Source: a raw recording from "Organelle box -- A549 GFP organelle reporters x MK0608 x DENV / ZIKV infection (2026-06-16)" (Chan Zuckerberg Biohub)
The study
Live A549 human lung adenocarcinoma cells carrying one GFP organelle marker and one mCherry virus reporter per well, with or without the matching virus (dengue or Zika), and given MK-0608, an inhibitor of viral genome replication, or its DMSO vehicle.

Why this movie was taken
It is one of 16 fields of well D2 (dengue virus plus MK-0608, 30 µM), filmed for comparison with infected DMSO and uninfected wells; nobody chose it for what it shows. Top left: GFP-TOMM20, mitochondrial outer membrane, maximum projection that may not span the whole cell depth. Top right: label-free phase, one plane. Bottom left: mCherry pAL40, dengue infection sensor; from general knowledge, not the record, such sensors are anchored in the endoplasmic reticulum and enter the nucleus once cut by the viral protease. Bottom right: merge, GFP green, mCherry magenta. Spinning-disk confocal, 0.353 µm per pixel. Only four frames, at 0, 6, 12 and 18 h after the first; filming began a few hours after virus was added, dose not given. Cells can move, divide or detach unseen between frames. Gamma 0.7, fixed contrast; bright parts can saturate; no bleaching, drift or focus correction.

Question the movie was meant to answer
Over 18 h with virus and MK-0608, do the sensor's distribution, the mitochondria, or cell number and shape change, and if so, when and in which cells?

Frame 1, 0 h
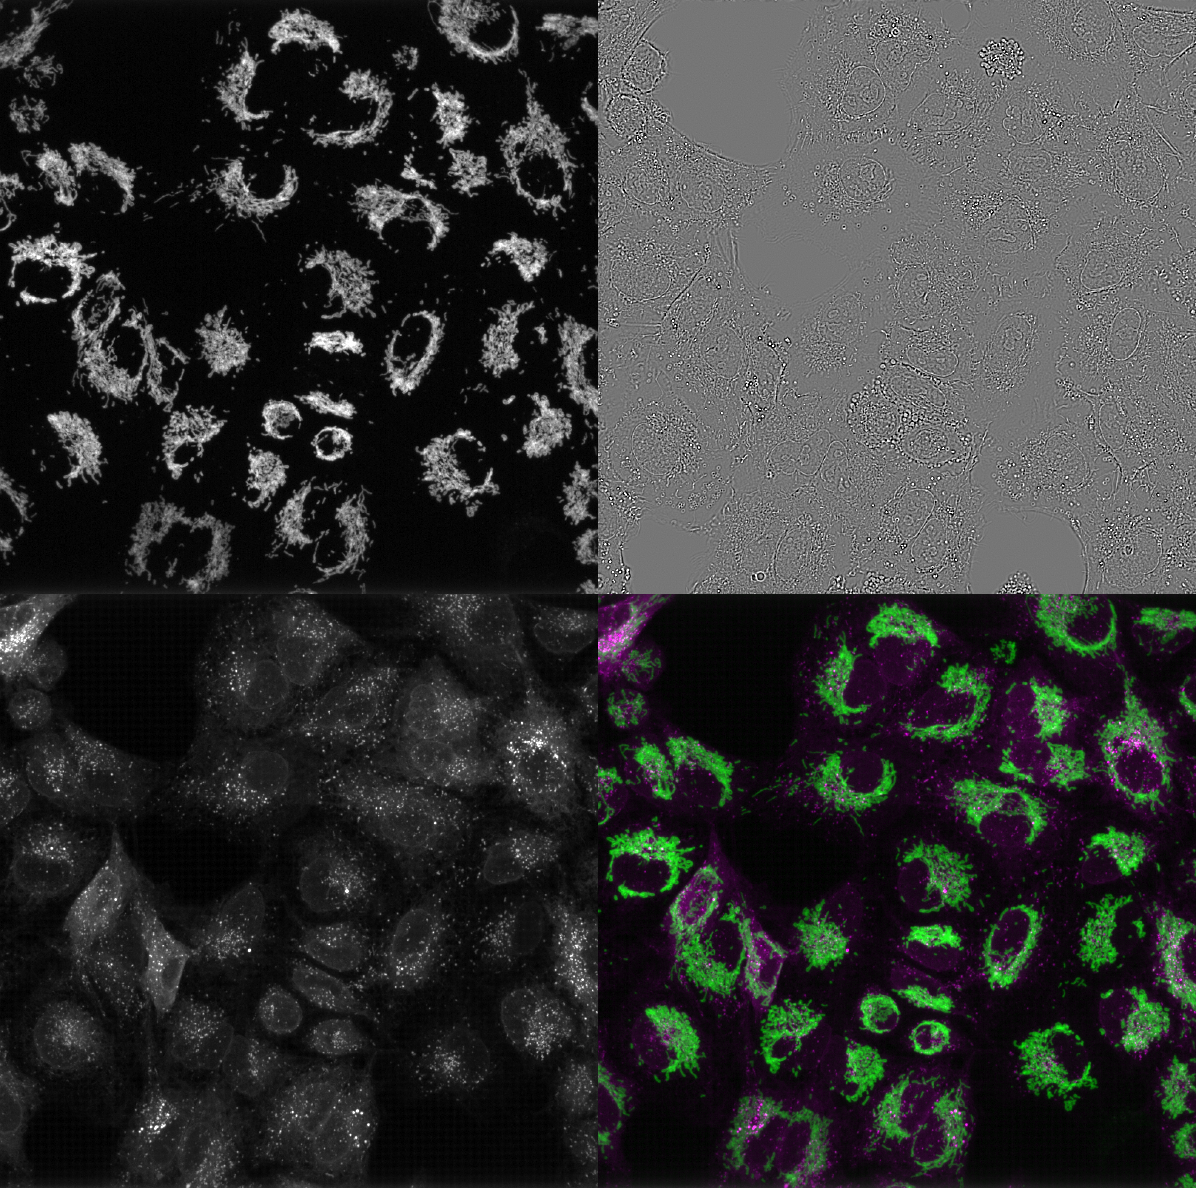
These A549 cells carry two reporters of how dengue would change them. TOMM20 outlines the mitochondrial outer membrane, and the sensor should sit on the ER until viral NS2B-NS3 protease cuts it and frees mCherry to enter the nucleus. Dengue normally translates its incoming RNA at the ER, then its polymerase, NS5, copies that RNA so that protease accumulates. MK-0608, a nucleoside analogue, should be phosphorylated by the cell and stop RNA synthesis, leaving only the little protease made from incoming genomes. In other work, dengue has been reported to elongate or fragment mitochondria, so their shape is a second readout.

At this first time point the cells are spread and attached, in a patchy monolayer with open gaps. Their mitochondria are dense networks of short tubules, mostly gathered to one side of the nucleus or encircling it, with a few separate pieces further out. Most cells hold the sensor as a dim haze with many puncta, perhaps mCherry accumulating in lysosomes, and no nucleus clearly stands out above its cytoplasm, so there is no convincing sign of cleavage yet. A few narrow cells are brighter throughout, probably from higher expression. Two small, rounder neighbours with ring-like mitochondria could be recent daughters, but their division was not seen.

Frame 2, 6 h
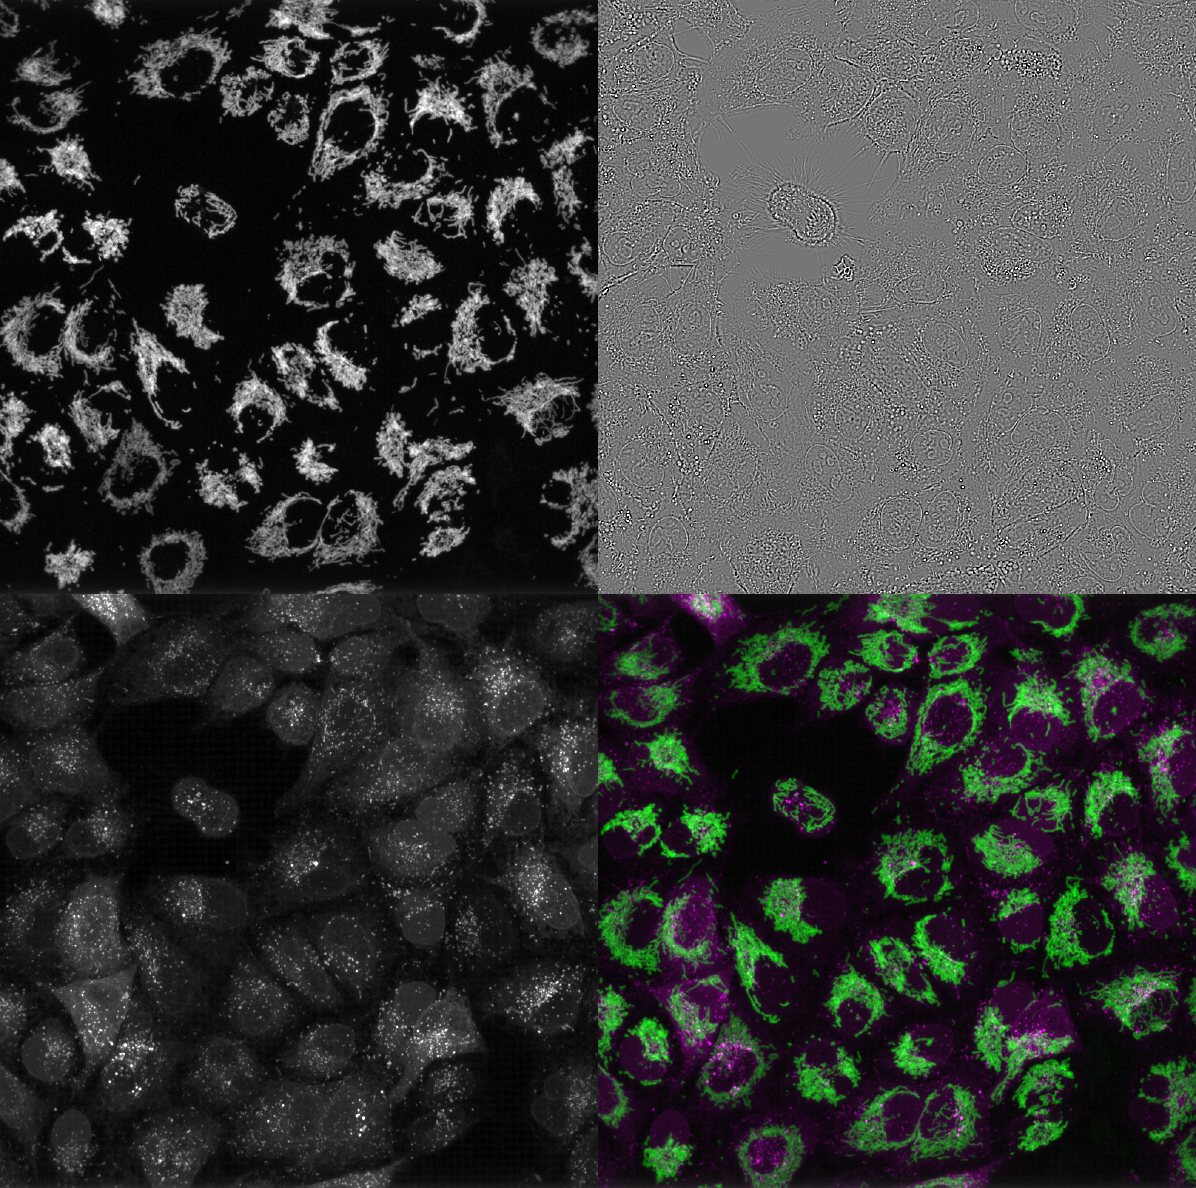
The cells are still growing and spreading under virus plus MK-0608. More cells fill the field and the open gaps have shrunk, through division, migration or both, since many cells cannot be matched across six hours. One cell in the remaining gap has rounded up, with fine retraction fibres holding it to the substrate and its mitochondria pushed to the cortex around a sparser centre. Its elongated, slightly waisted body suggests late mitosis, although a detaching cell cannot be ruled out.

The sensor remains mainly a haze with puncta, but a few cells now show smooth, oval nuclei slightly brighter than the cytoplasm beside them. Protease made from incoming genomes could release a little mCherry this way, but so could a thicker cell body over the nucleus or uncut reporter leaking in, so this is weak evidence of cleavage. Mitochondria keep their perinuclear, short-tubule networks, with no population-wide fragmentation or elongation. That fits blocked replication, but equally an early stage or uninfected cells.

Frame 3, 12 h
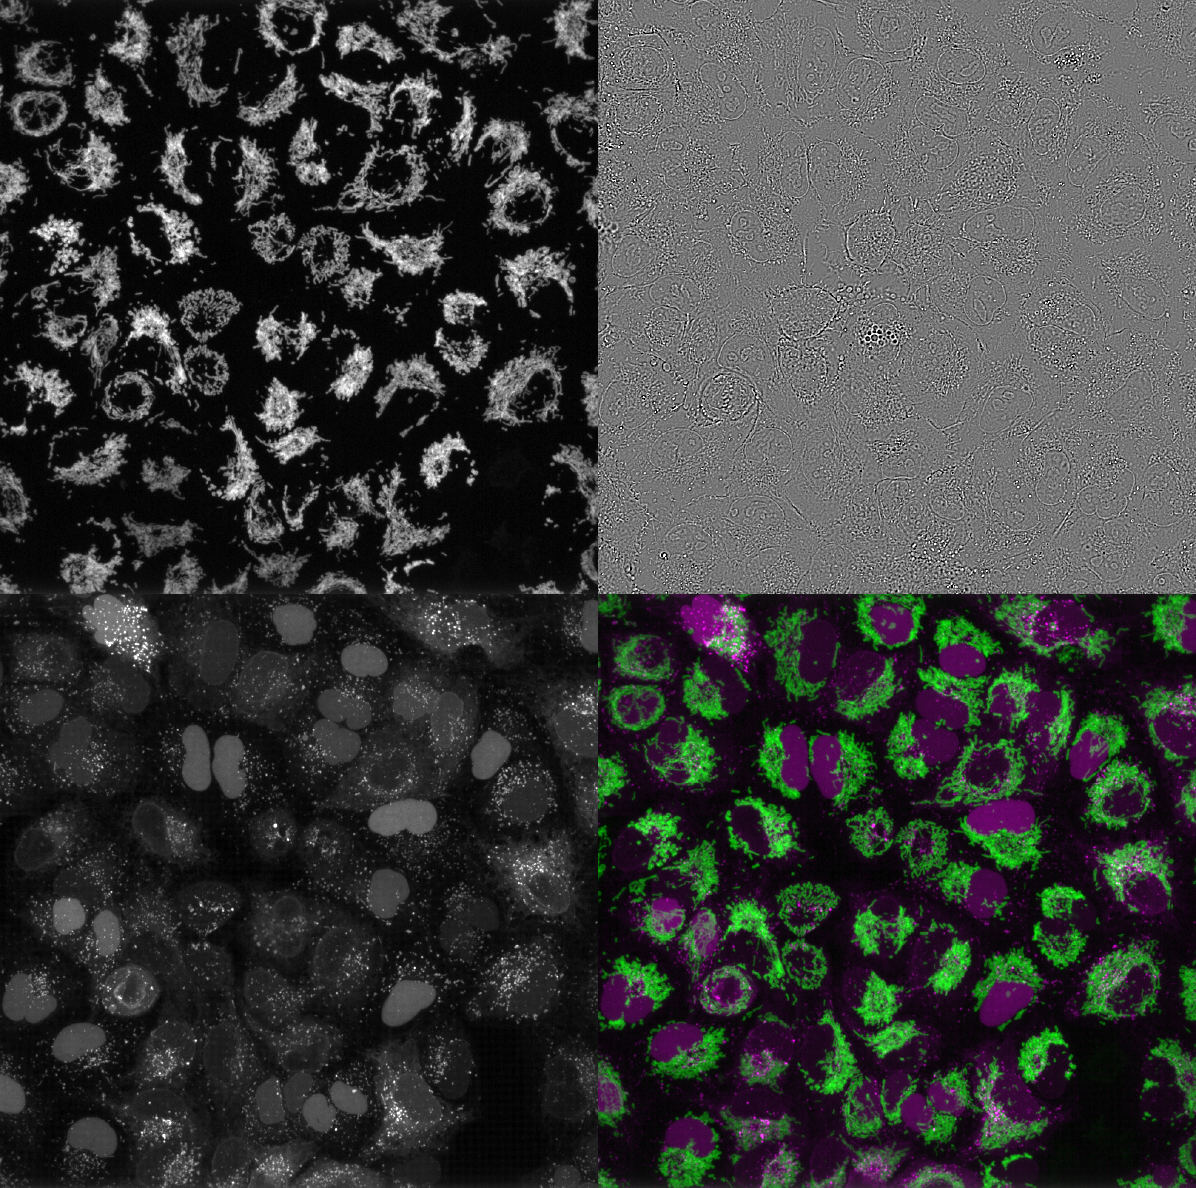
Dengue protease is now active in a sizeable minority of the cells. About seventeen of some fifty-five nuclei are evenly filled with mCherry at more than three times the level of their own cytoplasm, and another half-dozen exceed twice it, a contrast that cell thickness or slight leakage would hardly produce. Cut sensor has therefore probably been imported, so viral RNA must have been translated despite MK-0608. The protease could come from incoming genomes or from some residual replication; because cleavage cannot be reversed, even a little enzyme could build this signal over hours. Neighbouring cells still hold haze and puncta, suggesting unequal viral dose, timing, drug action or sensor level.

The strongly nuclear cells mostly keep dense tubular mitochondria beside the nucleus, so cleavage has not brought obvious fragmentation. A few cells have swollen, bead-like mitochondria, and their nuclei are no brighter than their cytoplasm, so stress unrelated to cleavage is possible.

The cells are also still dividing. The waisted cell is gone, and its former gap now holds two spread cells whose nuclei face each other with nearly equal mCherry, probably its daughters; both are strongly converted, so infection has not kept them from completing division. Elsewhere another cell has rounded in mitosis, its mitochondria in a ring and its sensor in membrane-like rings around a darker central plate, probably chromosomes. That pattern suggests largely uncut, membrane-bound sensor, although a nuclear readout means little once the nuclear envelope has opened.

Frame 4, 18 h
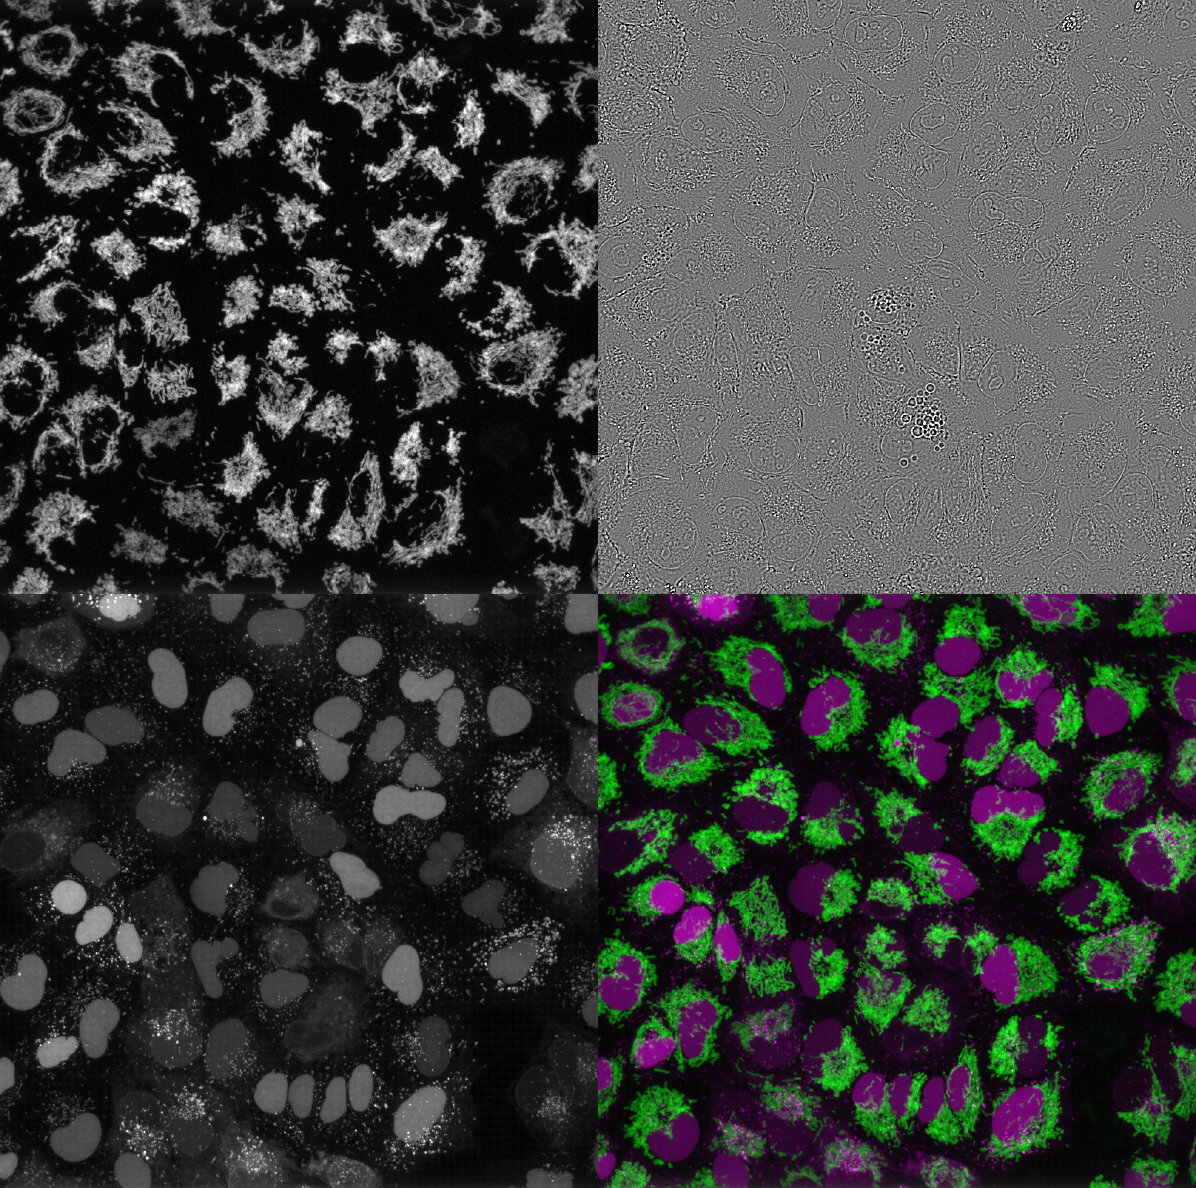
Sensor cleavage has spread from a minority of the cells to most of them. More than fifty of about sixty-six nuclei now hold over twice the mCherry of their own cytoplasm, at graded levels, while about eight cells keep haze and puncta. Two large cells with ring-like mitochondria, traceable from 12 h, had nuclei little or no brighter than the cytoplasm and have since filled them to more than five times that level. Cells that lagged were therefore converting, although daughters inheriting cut mCherry may add to the count: the mitotic cell is gone, and a third intensely filled nucleus now lies beside two that were already bright. MK-0608 has not prevented the signal. In an uninfected field with the drug almost no nuclei fill, so filling needs virus; in an infected field with vehicle nearly all had filled by 12 h, so the drug appears to delay cleavage by some hours rather than stop it. Slow accumulation from incoming genomes remains possible, but such a late, broad rise makes residual replication more plausible; new infections are another possibility.

The two converted cells keep tubular networks, so cleavage still precedes any obvious mitochondrial remodelling. A cell whose mitochondria were already swollen and bead-like at 12 h, when its nucleus was no brighter than its cytoplasm, has now moderately filled that nucleus. Swelling there came before detectable cleavage and does not mark a cell that escapes it. The layer remains spread and crowded, without widespread rounding or loss.

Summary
Dengue RNA is translated at the ER, and its protease should cut the sensor there, freeing mCherry to enter the nucleus. MK-0608 should block RNA copying but not translation of incoming genomes or existing protease. At 0 h the sensor is haze and puncta, with no convincing cleavage. At 6 h a few nuclei are slightly brighter, which is weak evidence. By 12 h about seventeen of some fifty-five nuclei exceed three times their cytoplasm, and by 18 h more than fifty of about sixty-six exceed twice it, at graded levels. Two traceable cells fill their nuclei between 12 and 18 h, so some cells convert late. Cleavage is irreversible, so the signal records accumulated protease activity rather than current replication. Slow cutting by early protease, residual replication and new infections could each contribute, as could daughters inheriting cut mCherry. Residual replication is plausible because half-maximal inhibition of dengue and related viruses has been reported at 5 to 15 µM (PMC4862633), not far below the 30 µM used. Mitochondria mostly remain short-tubule, perinuclear networks. Cells fill the open gaps by 12 h, still enter mitosis then, and remain spread at 18 h, so the population tolerates this stage of infection and treatment.

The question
The movie answers this largely. The sensor clearly changes: it is uncertain at 6 h, unmistakable in a minority at 12 h, and nuclear in most cells at 18 h. Uninfected fields, with drug or vehicle, show almost no filled nuclei through 18 h, so cleavage depends on virus. In one infected field with vehicle, more than a quarter of nuclei exceed twice their cytoplasm by 6 h and nearly all by 12 h, so MK-0608 appears to delay cleavage by roughly six hours without preventing it; one field per well cannot fix the size of that effect. Mitochondria show no matching population-wide change. A few cells carry bead-like mitochondria, and one of them had swollen before its nucleus began to fill, so swelling neither follows cleavage nor excludes it. Cell number rises from about forty to about sixty by 12 h and a little further by 18 h, through division, migration or both. The main individual shape changes are a waisted cell at 6 h, probably dividing, and a rounded mitotic cell at 12 h. Six-hour gaps hide conversion times, divisions and most cell identities.

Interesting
First, nuclear mCherry cells lose most cytoplasmic haze but keep puncta, clearly at 18 h. The haze is probably cleavable ER sensor and the puncta lysosomal mCherry that protease cannot reach; uninfected cells hold similar puncta, so these are not made by infection. I am fairly sure of the pattern, less of the identity; LysoTracker and a protease-resistant sensor would test it.

Second, many filled nuclei are indented, often facing the mitochondrial mass. One bean-shaped nucleus is traceable from 12 to 18 h. Viral membranes or rearranged cytoskeleton might press on it, since flaviviruses rearrange the cytoskeleton and the nuclear envelope protein SUN2 takes part (PMC10766649). But some uninfected A549 nuclei here are lobed too, uncut cells hide their outlines, and indentation is about as common with vehicle as with drug. Confidence is low; a constitutive nuclear marker and dsRNA staining would help.

Third, clusters of large refractile vesicles at 12 and 18 h appear to lie over cells whose nuclei remain dim. They could be lipid droplets or vacuoles in less permissive or stressed cells, or overlying debris. A similar cluster appears in an uninfected field with drug, so virus is not needed to make them. Confidence in a link to slow cleavage is low, with so few cells; lipid dye, viral antigen staining and more fields would distinguish these.

